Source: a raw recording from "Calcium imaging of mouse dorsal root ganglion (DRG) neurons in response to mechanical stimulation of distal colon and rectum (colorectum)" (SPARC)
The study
The authors remove mouse colorectum with its spinal nerves and DRGs (T12 to S1), keep them in 32–34°C Krebs solution, and stimulate the colorectum mechanically (distension, mucosal shear) and then chemically, to characterize its sensory neurons and map where they lie.

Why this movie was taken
It is one of many recordings, made per ganglion and stimulus, and was not selected for what it shows. It films the L2 ganglion of a male, 23 weeks, zymosan group. The stimulus, read from the file name, is probably graded distension (15 to 60 mmHg); onset times are not recorded. VGLUT2 sensory neurons express GCaMP6f (brighter when calcium rises); only a small share of a ganglion's neurons serve the colon. Widefield. Top: fluorescence, reduced in size. Bottom: same field, aligned, each spot's rise over baseline relative to its surroundings (black none, white 4%), lightly smoothed; it hides field-wide changes, and movement, focus shifts or debris can light it up. Rings or crescents when tissue shifts are probably dust. 175 frames, about 0.2 s apart, 0 to about 35 s (timed from this mouse's other recordings); one frame in 12 kept, so brief events may be missed. Scale unknown.

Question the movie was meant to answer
Do any neurons in this ganglion change their calcium signal during the recording, and if so which, when and for how long?

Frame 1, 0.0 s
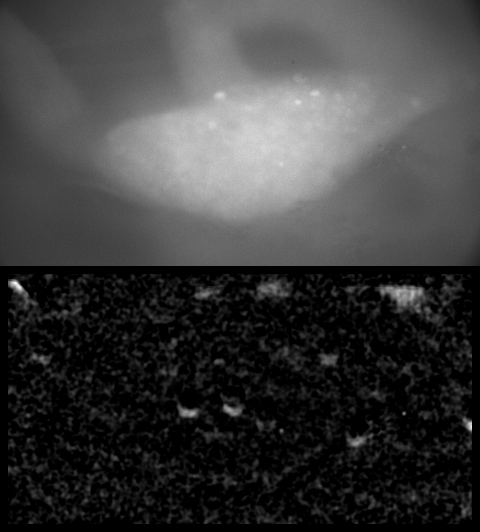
This is a whole L2 dorsal root ganglion, a packed cluster of sensory cell bodies, still wired through its spinal nerve to the colorectum. Each neuron sends one branch to the periphery and one toward the spinal cord. In colon afferents generally, stretch of the gut wall opens mechanosensitive channels in the endings. Spikes then travel to the soma, where voltage-gated channels admit calcium and GCaMP6f brightens within a fraction of a second, fading over about a second or so once firing stops. The probable distension asks which few L2 neurons serve the colon; zymosan, which can sensitize colon afferents in other work, may have altered their thresholds.

At this moment the ganglion shows no convincing neuronal activation. Its broad glow is summed resting GCaMP6f from many overlapping, out-of-focus somata, plus tissue autofluorescence. A few bright compact bodies, mostly along the upper margin, are probably neurons with high resting calcium or strong expression, or stressed cells; brightness alone does not mean firing. The map's crescents match no distinct soma and are probably dust against slightly shifted tissue, while the patches at its upper edge lie outside the ganglion. A faint point coincides with a small bright spot inside the ganglion, but a similar point lies outside it, so a calcium rise is not established.

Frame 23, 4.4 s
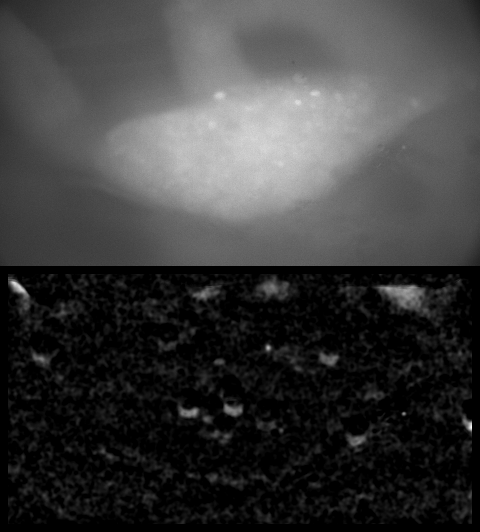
One small source at the ganglion's upper margin, between the bright bodies there, now gives the first clear candidate calcium response. It is absent from the map through 2.0 s, faint by 2.4 s and stronger, though uneven, from 3.0 to 4.4 s, reaching 2 to 3% above its surroundings in the fluorescence. If this is a neuron, calcium is probably entering its soma through voltage-gated channels with repeated spikes, since GCaMP6f would fade after a single short burst. No matching soma stands out at rest, so a small or partly buried cell is likely.

A fainter patch deeper in the ganglion brightens from about 0.4 to 1.2 s, is gone by 1.4 s, and returns on the same spot from 3.8 to 4.4 s. Two short rises at one fixed place fit a neuron firing in brief bursts.

The ganglion stays still throughout and the crescents are steady, which supports the dust reading and means neither rise needs movement to explain it. Nothing yet marks a distension, so both may be ongoing activity. Most other neurons show no local rise.

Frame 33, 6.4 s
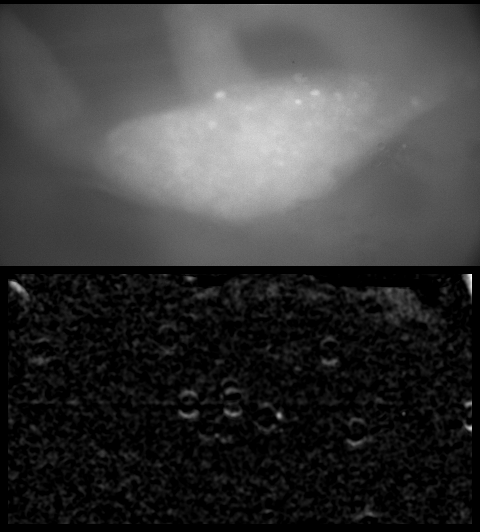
The ganglion is pulled away from its resting position between about 5.6 and 6.2 s and stays displaced, probably because the gut has begun to distend and tugs on the nerve. The single dust crescents open into paired arcs as tissue slides behind fixed specks. Bath flow could also move it, and the pressure itself is not recorded.

The upper-margin candidate completes a rise and fall across this moment. Its signal peaks near 5.0 s and is already dimming by 5.2 to 5.4 s, before the tissue moves, then fades to almost nothing by 6.4 s. If it is a neuron, firing probably slowed near the peak and calcium was then pumped out and buffered, a plausible pace for GCaMP6f. Its rise began about 3 s before the pull, so distension did not start it.

A second compact source inside the ganglion appears at 5.4 to 5.6 s, just as the pull begins, and strengthens through 6.4 s. It could be a newly firing soma, even one answering the stretch, but it sits on the rim of a ring that emerges with the shift, so it needs to outlast the movement to count. Most other neurons show no local rise.

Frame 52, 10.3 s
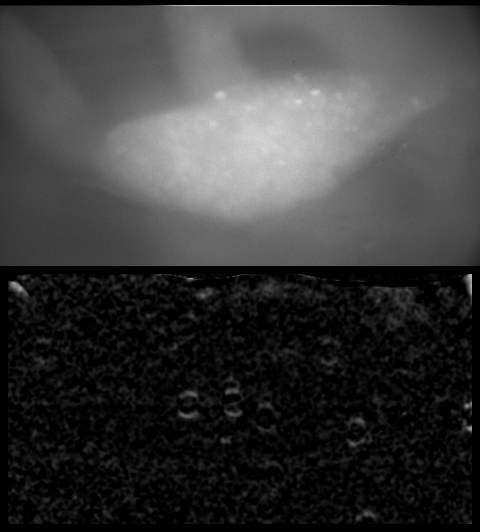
The second candidate, inside the ganglion, completes a rise and fall of about 3 s while the tissue is held displaced, and it is the stronger case for a neuron that fired. Its GCaMP6f signal peaks near 7.2 s, is still strong at 7.6 to 8.0 s, falls to a trace by 8.4 s and is gone by 9.1 s. The ring beside it outlasts it and the paired arcs persist, so the shift alone does not easily explain the loss. The source also stays in place, which argues against a drifting particle. Probably a spike train of a second or two let calcium into the soma, then firing stopped and pumps and buffers cleared it. It began with the pull, so it could be answering distension and adapting, but one coincidence cannot show that.

The upper-margin candidate briefly returns on the same spot, weakly, from about 7.2 to 7.8 s, again in steady tissue. Repeated rises at one fixed place favour a neuron over a particle. By 10.3 s no other soma shows a clear sustained rise, though the shallow dust arc deep in the ganglion brightens faintly near its end from about 9 s.

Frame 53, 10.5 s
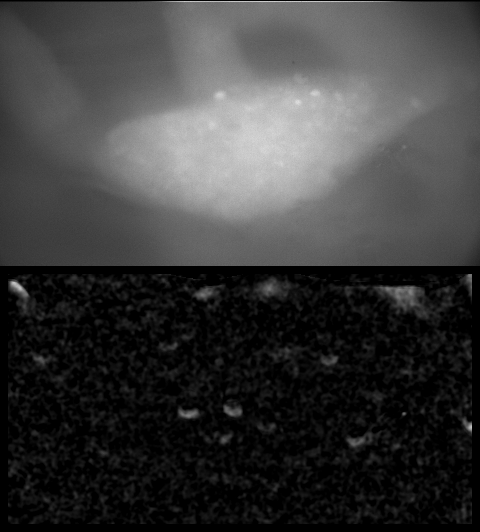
The ganglion springs back to its resting position within this 0.2 s step, probably because a distension has just ended and the nerve has slackened; no neuron shows a convincing new calcium response. Nearly all the paired arcs collapse together into single crescents along their lower sides, and the patches beyond the ganglion's upper edge brighten, restoring the arrangement of the first 5 s. Separate neurons would not change in such uniform shapes and synchrony, so this supports fixed dust against moving tissue. The displacement lasted about 4.8 s, close to the 5 s pressure steps used in earlier recordings with this kind of preparation (PMC6513768). Bath flow or handling could also move the tissue, but that duration favours gut pressure.

A faint patch inside the ganglion, just below the central arcs, was already there at 10.3 s and is only slightly larger now. It could be a soma with rising calcium, but it lies on a dust rim and needs to persist. The sharper point to the lower right lies outside the ganglion, on a bright speck, so it is probably displaced debris. Neither earlier candidate clearly reactivates.

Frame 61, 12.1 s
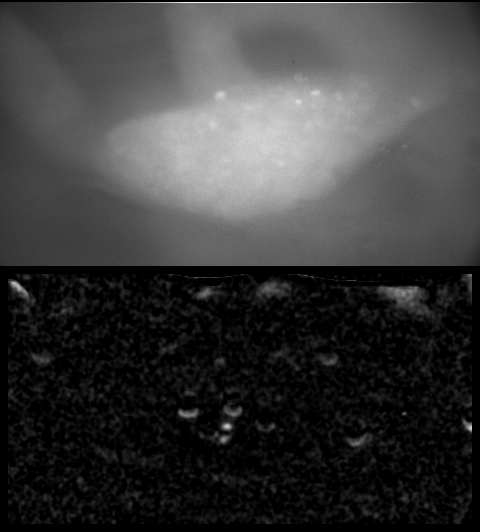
Two small neighbouring sources deep in the ganglion now give the strongest candidate calcium response since about 10 s. The upper one is barely detectable at 11.5 s, distinct by 11.9 s and brighter at 12.1 s. The lower one brightens more slowly, from about 11.3 s. The ganglion rests still from 10.5 to 11.9 s and has only just begun to leave that position at 12.1 s, so movement does not readily explain the rise, and the upper cell's firing seems to begin about half a second before the next pull. If they are somata, spikes are probably admitting calcium within a few tenths of a second, as GCaMP6f can report. Two adjacent neurons could be firing, or a dust rim could be splitting the signal of one.

The faint patch at 10.5 s lay on the lower source's position and spread into a shallow dust crescent by 10.7 s, so dust contributes there. Yet the spot is already brighter than when the tissue sat at this same position at the start, so calcium may have been creeping up. A faint point at one bright upper-margin body appears from 10.7 s without growing, probably from displacement. No other soma clearly responds.

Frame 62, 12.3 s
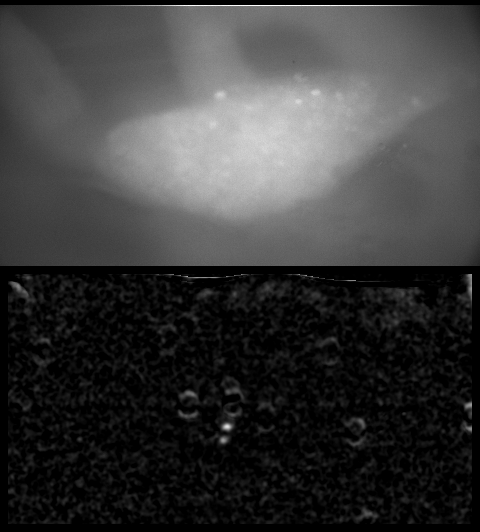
The two neighbouring sources deep in the ganglion hold their calcium signal through a tissue shift, which makes them the best evidence so far for neurons firing. Within this 0.2 s step the ganglion is pulled away from rest a second time, in the same direction as near 6 s: the single dust crescents reopen into paired arcs and the patches beyond its upper edge fade. A second distension step is the likely cause. Both sources stay compact, in place and at least as bright, as expected if GCaMP6f inside fixed somata is reporting calcium still high from recent or continuing spikes.

The shallow dust crescent beside the lower source vanishes while that source remains. Two adjacent cells now seem likelier than one signal split by a dust rim, though neither has a distinct soma in the fluorescence.

The faint point at the upper-margin body disappears and the speck outside the ganglion nearly does, supporting displacement for both. No other neuron clearly responds.

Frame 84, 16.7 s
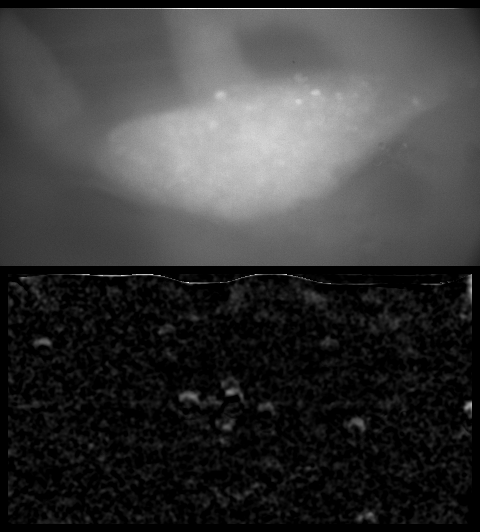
The two neighbouring candidates deep in the ganglion now complete their calcium responses, at different paces. The lower one fades first, weak at 13.1 s and almost gone by 13.7 s. The upper one peaks near 12.9 s, is still bright at 13.5 s and leaves only a faint patch by 14.9 s, so its signal lasted about 3 s from its start near 11.5 s. The separate timing strengthens the case for two cells, perhaps with the upper firing longer or more intensely. Once spikes stop, calcium pumps and buffers probably clear the soma, and GCaMP6f dims.

The ganglion finishes its second displacement by about 12.7 s, going roughly one and a half times as far as in the first, and is then held steady to 16.7 s. Movement therefore does not explain the fading, and a larger displacement is what a higher gut pressure would give.

Two weaker rises follow in this still tissue. The spot that flickered at 0.8 and 4.2 s brightens again from 15.5 to 15.9 s, and the upper deep cell's position brightens from 16.3 to 16.7 s, probably brief renewed firing in each. No other neuron clearly responds.

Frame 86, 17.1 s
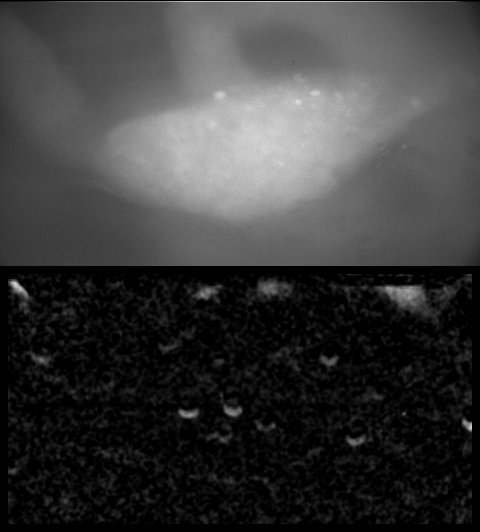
The ganglion slips back to its resting position, probably because a second distension step has ended, and no neuron shows a convincing new calcium response. Most of the return is over by 16.9 s. By 17.1 s the dust crescents have moved together from the upper to the lower sides of their fixed positions, while the patches beyond the ganglion's upper edge brighten, restoring the arrangement seen at the start and at 10.5 s. This second displacement lasted about 4.8 s, like the first, and went further. Timed, growing pulls suggest stepped gut pressure better than bath flow.

The faint patch at the upper deep cell's position weakens at 16.9 s and is almost gone at 17.1 s, as a shallow dust crescent returns just below it. It had brightened while the tissue was still held and on the cell's own position, so a short burst of renewed firing stays likely, though its fall overlaps the return. The faint point at the upper-margin body and the speck outside the ganglion also return with this position, supporting displacement for both.

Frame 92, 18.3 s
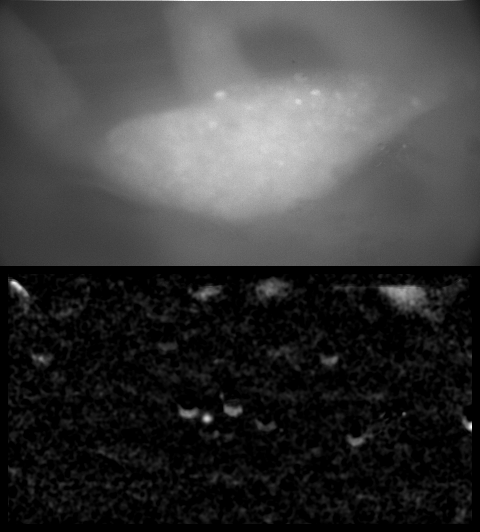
A neuron in the middle of the ganglion has probably begun to fire, giving one of the cleanest calcium rises so far. A compact source between the two central dust crescents is absent through 17.5 s, faint at 17.7 s, distinct by 17.9 s and brighter at 18.1 and 18.3 s. This build-up over about half a second fits several spikes whose calcium entries add up in the soma faster than pumps clear them; a single brief burst would more likely have peaked and begun to dim. The ganglion has been back at rest since about 17.1 s and does not move during the rise, so neither a tissue shift nor an ongoing pull explains it.

The source lies on the spot that flickered at 0.8, 4.2 and 15.7 s, so this is probably the same neuron firing more strongly. It is several source-widths from the upper deep cell active near 12 s, so it is a separate neuron. No distinct soma stands out there, and its earlier bursts at rest argue for ongoing activity rather than a response to gut stretch. No other neuron clearly responds.

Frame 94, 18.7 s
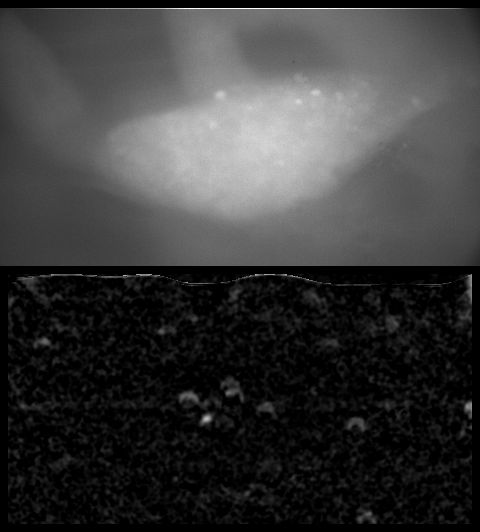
The neuron in the middle of the ganglion keeps its calcium signal while the tissue is pulled away from rest for a third time, which strengthens the case that it is firing. Its compact source is bright at 18.5 s and remains in place at 18.7 s, even as the dust crescents flip from their lower to their upper sides and the patches beyond the ganglion's upper edge disappear. The signal therefore stays with the tissue, as GCaMP6f inside a soma should, and not with the dust. Calcium is probably still high from recent or continuing spikes. Because the rise began about 0.8 s before the ganglion moved, the pull, probably a third distension step, is unlikely to have started it.

The source looks slightly dimmer and elongated at 18.7 s. Firing may be easing and clearance starting to win, but the shift alone could blur it, so I would not call this the decline yet.

Most of the displacement falls between 18.5 and 18.7 s. The new faint patch below the ganglion and the widened central crescent appear with it and are probably not neurons. No other soma clearly responds.

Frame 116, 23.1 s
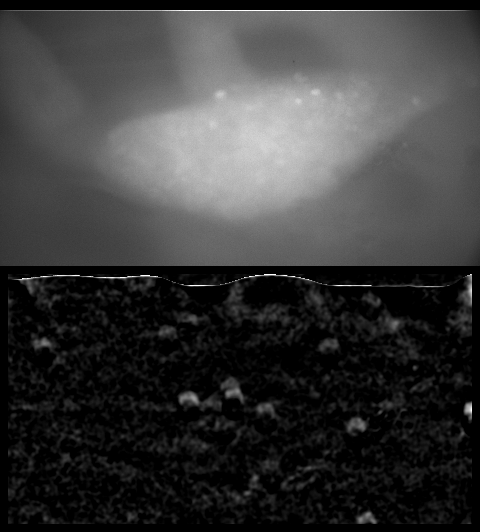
The neuron in the middle of the ganglion completes its main calcium response. Its GCaMP6f signal dips near 18.9 s, peaks again at 19.5 s and falls to little more than background by 20.1 s. The dip may separate two bursts, or the third displacement, complete by 18.9 s, may have blurred it. Calcium was raised for a little over 2 s from 17.7 s, probably by sustained spiking that stopped soon after 19.5 s, letting pumps and buffers clear the soma. The dust crescents barely change across that fall, so displacement does not explain it. A weaker rise on the same spot from 20.5 to 20.9 s suggests one more short burst, and then it stays quiet to 23.1 s.

The ganglion is meanwhile held steady, further from rest than in the first two displacements, which fits a higher pressure step. The faint patch between the central crescents holds with them, so it is probably dust.

A small source just inside the ganglion's lower margin rises from about 22.5 s and is faint but distinct at 22.9 and 23.1 s, in still tissue. It lies among streaks along that edge, so it is only a candidate neuron. No other neuron clearly responds.

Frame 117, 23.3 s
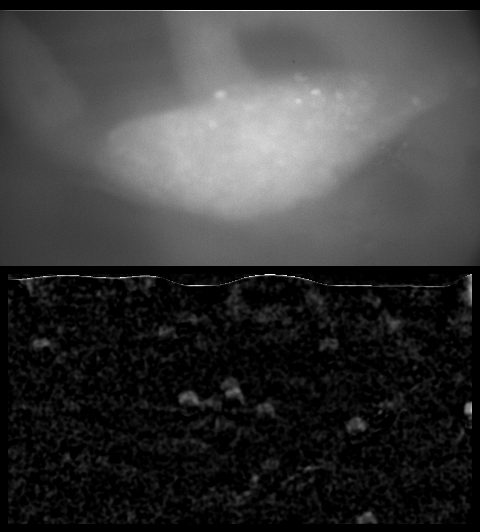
The small source just inside the ganglion's lower margin holds its raised signal through this 0.2 s step, and no other neuron begins a calcium response. If it is a soma, spikes since about 22.5 s have kept its calcium up, though the rise is only about 1% above its surroundings. The mid-ganglion neuron stays quiet.

The dust crescents inside and outside the ganglion dim together, along with the streaks on the lower edge and the patches near the upper margin. Neurons shutting off calcium would not fade in such unison, nor would they do so beyond the ganglion. The fluorescence shows the ganglion still held at its displaced position, so this dimming is probably the map's smoothing over neighbouring frames and not yet a move or a change in the cells. The faint patch between the central crescents fades with them, which further supports dust there over a soma with lingering calcium.

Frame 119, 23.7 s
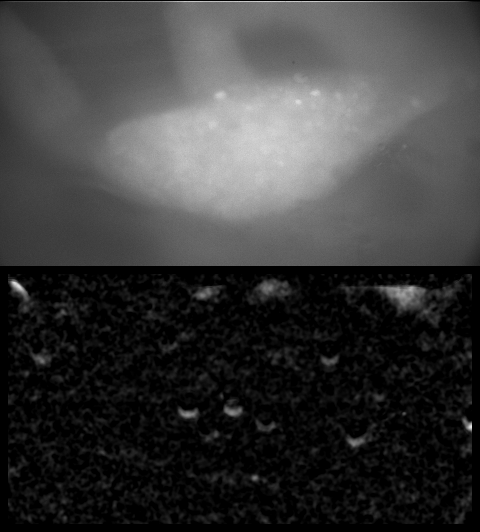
The small source just inside the ganglion's lower margin keeps its signal while the tissue returns to rest around it, which strengthens it as a candidate firing neuron. It was already raised before the shift and is more compact and slightly brighter at 23.5 and 23.7 s, keeping its place in the tissue as the streaks around it fade. That is what GCaMP6f in a fixed soma would do if spikes were admitting calcium. The rise is still small and no distinct soma stands out, so it needs to fade while the tissue is still.

The ganglion itself moves mostly between 23.3 and 23.5 s, ending a third displacement of nearly 5 s. The dust crescents flip to their lower sides, and the patches beyond its upper edge and the speck outside it return, as at 10.5 and 17.1 s. Three holds of about the same length, each further from rest than the last, fit stepwise gut distension with a release of about 1.6 s between steps. The mid-ganglion neuron stays quiet.

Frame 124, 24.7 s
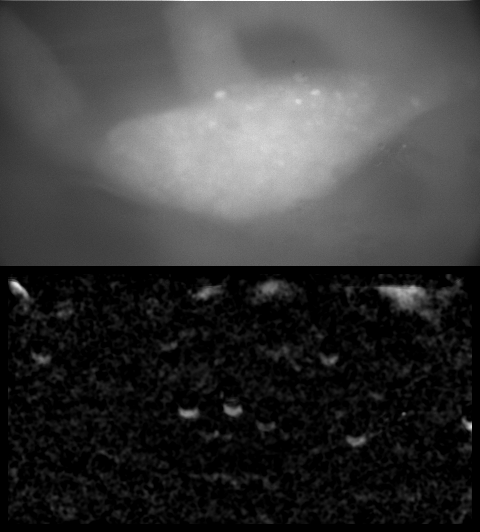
The small source just inside the ganglion's lower margin fades, completing a candidate response of roughly 1.5 s that began near 22.5 s. Its signal is clear at 23.7 s and still visible at 23.9 s, barely distinguishable at 24.1 s and gone by 24.3 s, without returning by 24.7 s. The ganglion is at rest and the dust crescents stay nearly steady meanwhile, so no large shift explains the loss, which is the test I set. Its rise also began in still tissue. If it is a soma, a short burst of spikes late in the third displacement probably raised its calcium, and pumps and buffers then cleared it at a pace GCaMP6f could follow.

The case remains weaker than for the deep and middle cells. The rise was small and lay among edge streaks, and a faint streak reappears along this margin as the source dims, so slight local movement or refocusing of a bright spot could mimic it.

The mid-ganglion neuron stays quiet, and no other cell clearly responds.

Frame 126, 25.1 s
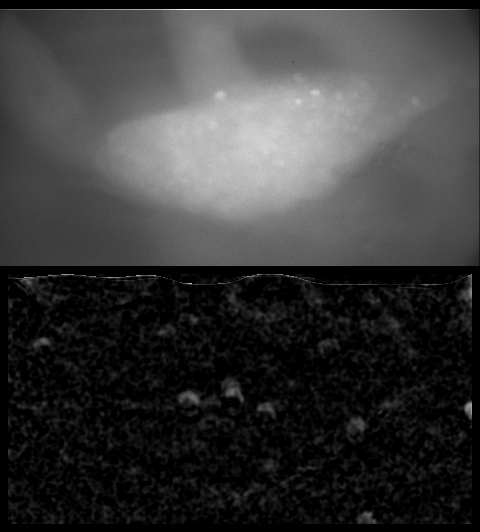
No neuron clearly begins a calcium response here. Instead, the ganglion is pulled away from rest for a fourth time, mostly in the last 0.2 s. At 24.9 s the dust crescents are still on their lower sides and the patches beyond the ganglion's upper edge have only dimmed. By 25.1 s the crescents have flipped to their upper sides, and those patches and the speck outside the ganglion have gone. A faint patch also appears below the ganglion, as it did at 18.7 s, so it is probably dust too. The four pulls begin about 6.5 s apart, near 5.6, 12.1, 18.5 and 24.9 s, which is the regularity of a timed stimulus; a fourth distension step is the likely cause, acting through the nerve.

The right-hand central crescent now extends upward as a taller patch. A soma could be adding signal there, but the patch appears with the shift, so it needs to change while the tissue is still. The lower-margin candidate and the mid-ganglion neuron show no clear return.

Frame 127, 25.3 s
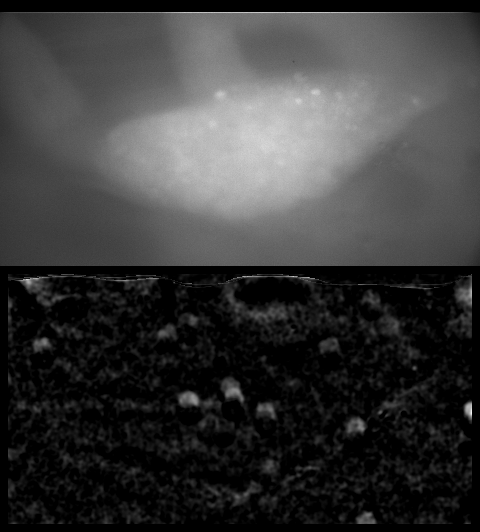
The ganglion is pulled further still, beyond any earlier displacement, and no neuron convincingly starts to fire. Displacements of about 0.4, 0.65 and 0.8 of this one came before, each larger than the last, as expected if gut pressure is being raised in steps. In earlier work with this kind of preparation the steps were 15, 30, 45 and 60 mmHg (PMC6513768), so this is probably the highest pressure, when colon afferents that respond to wall stretch should fire most.

The dust crescents brighten together on their upper sides, inside and outside the ganglion, and darker areas deepen below several of them. Fixed dust shading tissue that slides beneath it would produce such pairs, whereas a calcium rise would brighten a soma without a matching dark side. Streaks along the ganglion's lower edge and a rim around the dark gap beside the nerve root strengthen too, as tissue boundaries would when they move.

The taller patch at the right-hand central crescent persists as a dim cap above a brighter crescent. The cap could hide a soma with raised calcium, but the crescent beneath it brightens with the other dust, so it does not count. The mid-ganglion and lower-margin candidates show no clear return.

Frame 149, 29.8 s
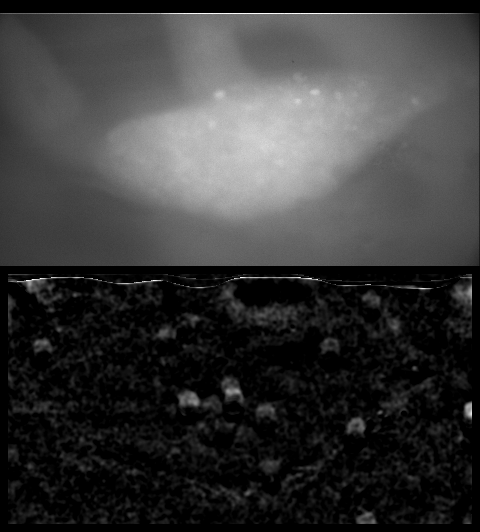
The mid-ganglion neuron probably fires again, more weakly, while the ganglion is held at its furthest displacement. Its compact source, on the same spot that responded near 18 s, rises from 27.6 s, is clearest at 28.2 to 28.4 s, dimmer at 29.0 s and gone by 29.4 s. The tissue is still throughout, so spikes admitting calcium, then clearance from the soma, fit better than displacement. The burst starts some 2.5 s into the hold and is smaller than the one that began at rest near 17.7 s. A stretch-driven cell would be expected to fire from the onset and more strongly at higher pressure, so ongoing activity explains this neuron better.

The upper-margin candidate also returns briefly, from about 25.7 to 26.6 s, faint but on its original spot and in steady tissue. Its third rise at one place makes a neuron likelier than a particle.

The dim cap above the right-hand central crescent stays almost constant for 4.5 s, unlike the transient calcium signals earlier, so it is probably overlapping dust. No other neuron clearly responds.

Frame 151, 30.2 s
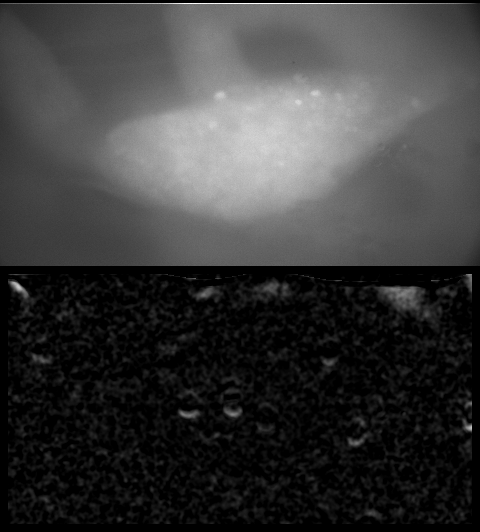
No neuron convincingly starts to fire while the ganglion swings back to rest, probably as the fourth and largest distension step is released. At 30.0 s the single dust crescents have opened into paired arcs, and by 30.2 s most have collapsed onto their lower sides. Patches brighten beyond the ganglion's upper edge as the lower-margin streaks vanish. The cap over the right-hand central crescent shrinks to a thin rim with the dust, supporting that reading, and the mid-ganglion source stays off.

The ganglion has now been displaced four times, each for nearly 5 s, each further than before, with rests of about 1.6 s between. So regular a staircase points to the graded distension named in the file and gives a usable stimulus clock, though pressure itself is not recorded.

On that clock the deep upper cell (from 11.5 s) and the mid-ganglion cell (from 17.7 s) began firing 0.5 to 0.8 s before a pull, while the tissue was still at rest, so the pulls did not clearly trigger them. Only the source that began near 5.5 s started with a pull, and it did not answer the larger ones.

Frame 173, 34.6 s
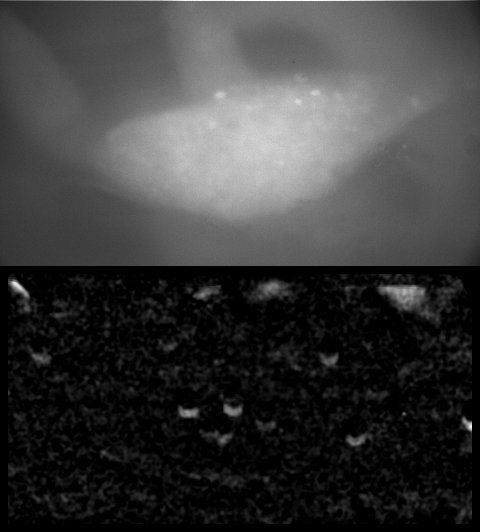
The ganglion is back at rest after its fourth displacement, and the lower deep cell probably fires again. The dust crescents remain on their lower sides, and the patches beyond the ganglion's upper edge stay bright, from 31.0 to 34.6 s, as in the first 5 s before any pull. No fifth pull comes, so the distension series has probably ended.

A small point strengthens from about 31.4 s at the end of the shallow central crescent, exactly where the lower deep source lay near 12 s. It reaches the same strength as then, about 1.5% above its level at earlier visits to this resting position, and holds from 32.0 to 34.6 s. The dust there has not moved, and other crescents do not brighten with it, so renewed spiking that keeps calcium raised for 3 s or so is likelier than dust. Coming more than a second after the last release, it is not a response to held stretch, though an after-discharge is possible.

The deep upper, mid-ganglion and upper-margin sources stay quiet, so returning to this position does not itself produce their signals, which favours calcium in those cells.

